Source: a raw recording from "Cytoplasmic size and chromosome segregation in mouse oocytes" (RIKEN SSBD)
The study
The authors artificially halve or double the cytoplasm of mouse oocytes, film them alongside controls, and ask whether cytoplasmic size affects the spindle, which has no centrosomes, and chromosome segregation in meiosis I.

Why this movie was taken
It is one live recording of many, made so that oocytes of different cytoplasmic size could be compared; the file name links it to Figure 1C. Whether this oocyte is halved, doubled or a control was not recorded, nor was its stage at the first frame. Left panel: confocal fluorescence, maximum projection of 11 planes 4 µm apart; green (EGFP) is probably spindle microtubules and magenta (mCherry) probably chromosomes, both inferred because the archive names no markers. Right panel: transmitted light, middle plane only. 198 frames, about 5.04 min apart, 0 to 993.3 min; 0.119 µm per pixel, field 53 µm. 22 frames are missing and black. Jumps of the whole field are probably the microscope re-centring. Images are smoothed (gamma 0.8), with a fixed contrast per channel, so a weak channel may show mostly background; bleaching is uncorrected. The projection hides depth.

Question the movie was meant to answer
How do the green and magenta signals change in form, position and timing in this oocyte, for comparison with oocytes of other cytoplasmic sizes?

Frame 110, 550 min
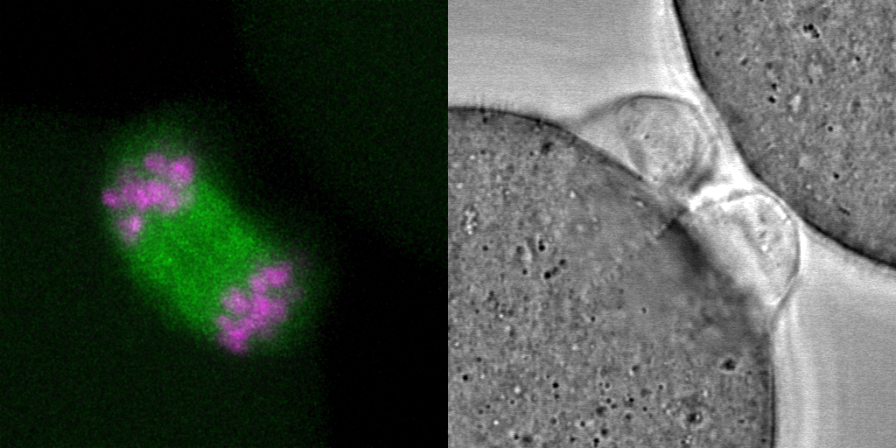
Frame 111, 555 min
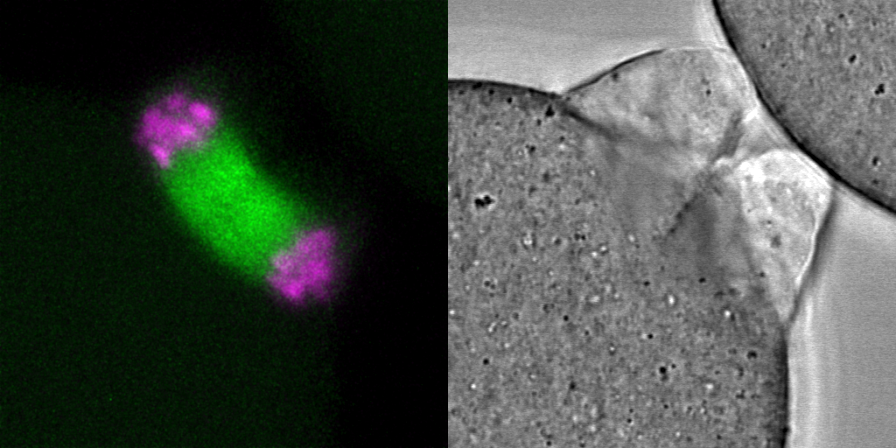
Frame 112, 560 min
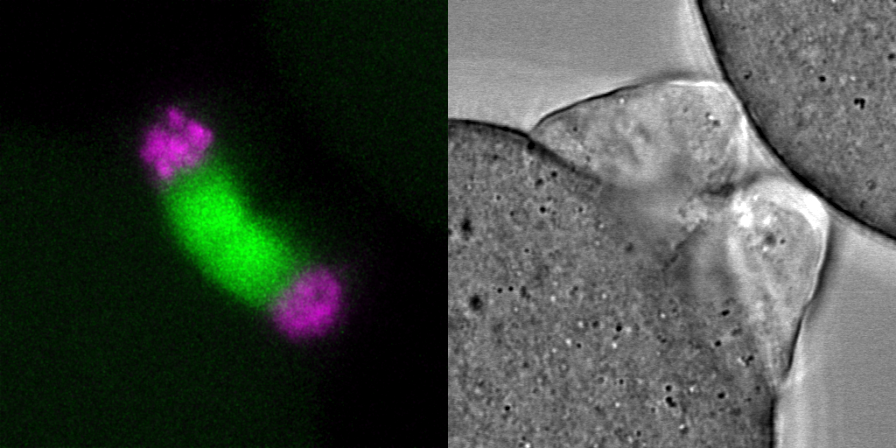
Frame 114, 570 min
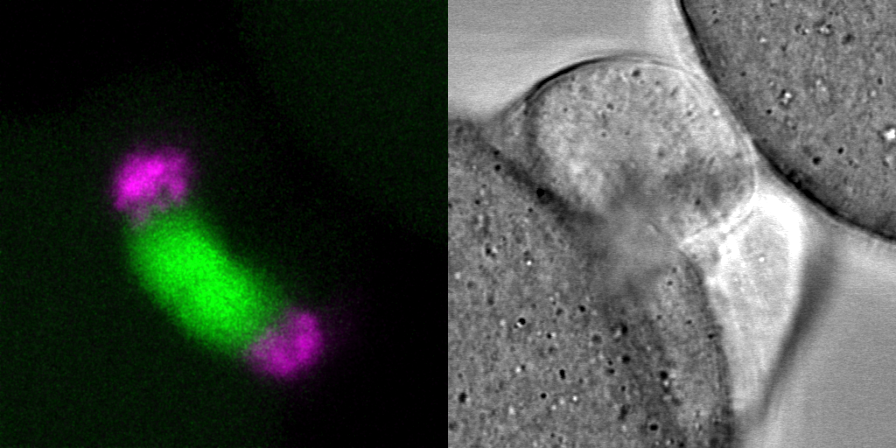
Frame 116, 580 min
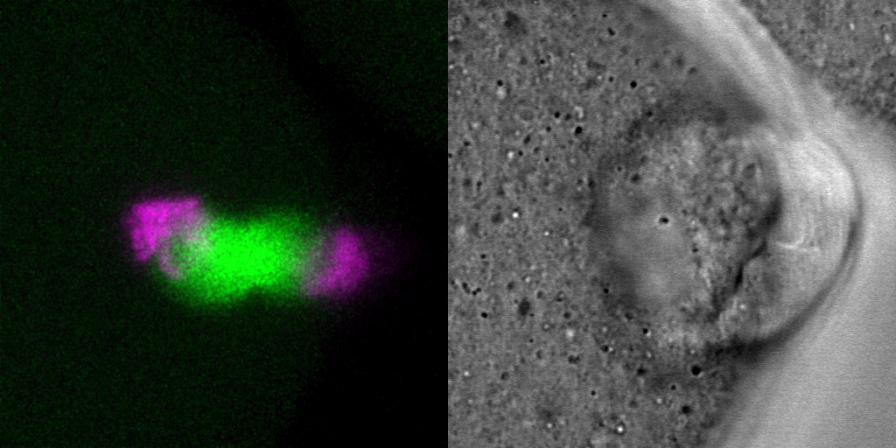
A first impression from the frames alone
Anaphase I cortex raises two protrusions, one per homolog set, while the spindle lies parallel to the surface. Seen: the cortex is smooth at 544 min. By 550 min two organelle-poor bulges with a cleft between them stand over the two chromosome sets, and both grow to 570 min. Established: paired protrusions followed by spindle rotation and collapse of one are described for mouse anaphase II. In meiosis I the spindle usually reaches the cortex pole-first and one protrusion forms. Inference: each homolog set may independently signal to the cortex, so which set is expelled is settled late by competition between two candidate polar bodies. An off-axis or poorly migrated spindle could produce this, which may bear on cytoplasmic size.

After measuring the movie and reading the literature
Two bulges before one first polar body
In one mouse egg cell of four filmed, and less clearly in two others, a division with the spindle lying nearly flat under the surface raised two bulges, one beside each chromosome set, before a single polar body formed.

A mouse oocyte usually sends one pole of its first meiotic spindle to the surface, and one polar body grows around it. Here the spindle entered anaphase lying nearly flat: about 7° from parallel (1-16° under jitter), its centre about 7.5 µm below a smooth membrane. One frame later two bulges stood beside the two chromosome sets, with a cleft facing the midzone. The observation is right. Two details change. Only the upper bulge keeps growing to 570 min; the lower levels off from frame 112. And 'organelle-poor' means reduced: a first texture test failed, but a speck count that recognises the clear spindle zone finds about half the ooplasm's density.

At the first twin frame almost none of either chromosome outline lay inside a bulge (0.13 and 0.01); two frames later nearly all did (0.99 and 0.91). Bulges therefore seem to precede chromosome entry, but chromosomes are projected over depth and the cortex is one plane, so overlap is not proof of position. After a missing frame the projected axis had swung about 38° and shortened; the furrow tightened and one polar body remained. By continuity the set in the larger bulge stayed in the egg. That is one event.

Counts: 1 of 4 oocytes shows separate twin bulges over several frames. L18 (4-6° from parallel) shows two lobes and a notch in one frame; L14 (about 15°, 4-25°) shows only shallow swellings in one frame; both then make one polar body. L36 splits from a central spindle into near-equal cells. The notches in L14 and L18 face open medium, so a neighbour is not needed for a notch, though contact may shape the bulges here.

The best account is geometric: a parallel, near-surface spindle brings both sets and the midzone close to the membrane, so two swellings and a furrow arise together and rotation resolves them. This is established for meiosis II. For meiosis I the nearest paper, PMC6168559, reports near-cortex non-perpendicular spindles averaging 7.1 µm, early furrowing of the adjacent cortex and later asymmetric division, but in the passages I read no paired bulges. What is left as new is one clear live example.

Not tested: whether each homolog set signals separately, or competition decides. There is no actin, myosin or Ran marker and no 3D outline, so a single protrusion cut by the furrow remains open (about 35%). No link to cytoplasmic size can be drawn. The source paper was not found; its abstract does not mention this.

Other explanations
1. One protrusion divided by the midzone furrow (about 35%; may act together with the best explanation). For: cleft faces the midzone in 3 of 3 near-parallel spindles; near-cortex MI midzones are known to furrow adjacent cortex early; L14 and L18 look more like a notch than two outgrowths. Against: here two rounded bulges rise clear of the former outline at frame 110. Needs 3D; not excluded.
2. Pressing by the neighbouring oocyte (about 10% as cause; probably shapes the bulges). For: bulges touch the neighbour here, in the one oocyte with the clearest twin. Against: the notches in L14 and L18 face open medium.
3. Generic blebbing (about 4%). Against: onset within one 5-min interval of segregation, one bulge per set, smooth cortex elsewhere in the field.
4. Image processing (under 2% for the bulges). The bulges are in the transmitted-light panel, a single plane, not the projection, averaging or a splice. But chromosome positions come from a projection, so 'inside' or 'beneath' a bulge could be overlap in depth, and a single plane could cut one curved protrusion twice. Rotation out of plane is inferred from foreshortening.
5. Altered cytoplasmic size. Untestable: classes unrecorded, 4 oocytes.

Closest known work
Nearest: PMC6168559 (opened passages), mouse meiosis I. Same: untreated non-perpendicular MI spindles near the cortex, mean midzone-to-cortex 7.1 µm (n=14; here about 7.5), early furrowing of adjacent cortex (n=11), asymmetric division when one pole anchors (n=13). It cites a contested earlier claim of MII-like rotation in MI. Differs: two empty protrusions are stated for MII only, and whether protrusion precedes spindle entry in MI is called unknown before its own tests; passages read do not describe paired MI bulges. Figures and movies not viewed.
PMC8448345 (opened passages), anaphase II: same twin protrusions, invagination at the midzone, rotation, collapse of one, stochastic choice. Differs: meiosis II, with actomyosin markers and 3D.
PMC3179692 (opened passages), MII: cap protrusion plus one-sided furrow turns the spindle.
PMC3690527 (opened passages): Cdc42-GTP in two protrusions in anaphase II, a distinct cap in MI; Cdc42 seems dispensable for the first polar body.
PMC7341875 (searched passages): nothing on twin bulges returned.
Left as new: one clear live example of paired bulges in meiosis I, rising before chromosome overlap.

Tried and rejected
Local SD for organelle content: did not separate bulges from ooplasm; kept as a negative, replaced by the speck count with a positive control. Automatic edge search for cortex angle: noisy (edge distances 21-120 px), used only as a cross-check. Two-cluster chromosome angle before segregation is meaningless; green axis used. Magenta spread is inflated by neighbours' chromosomes; checked by eye. Size link dropped. Searches on zona-free and first polar body orientation gave no match.

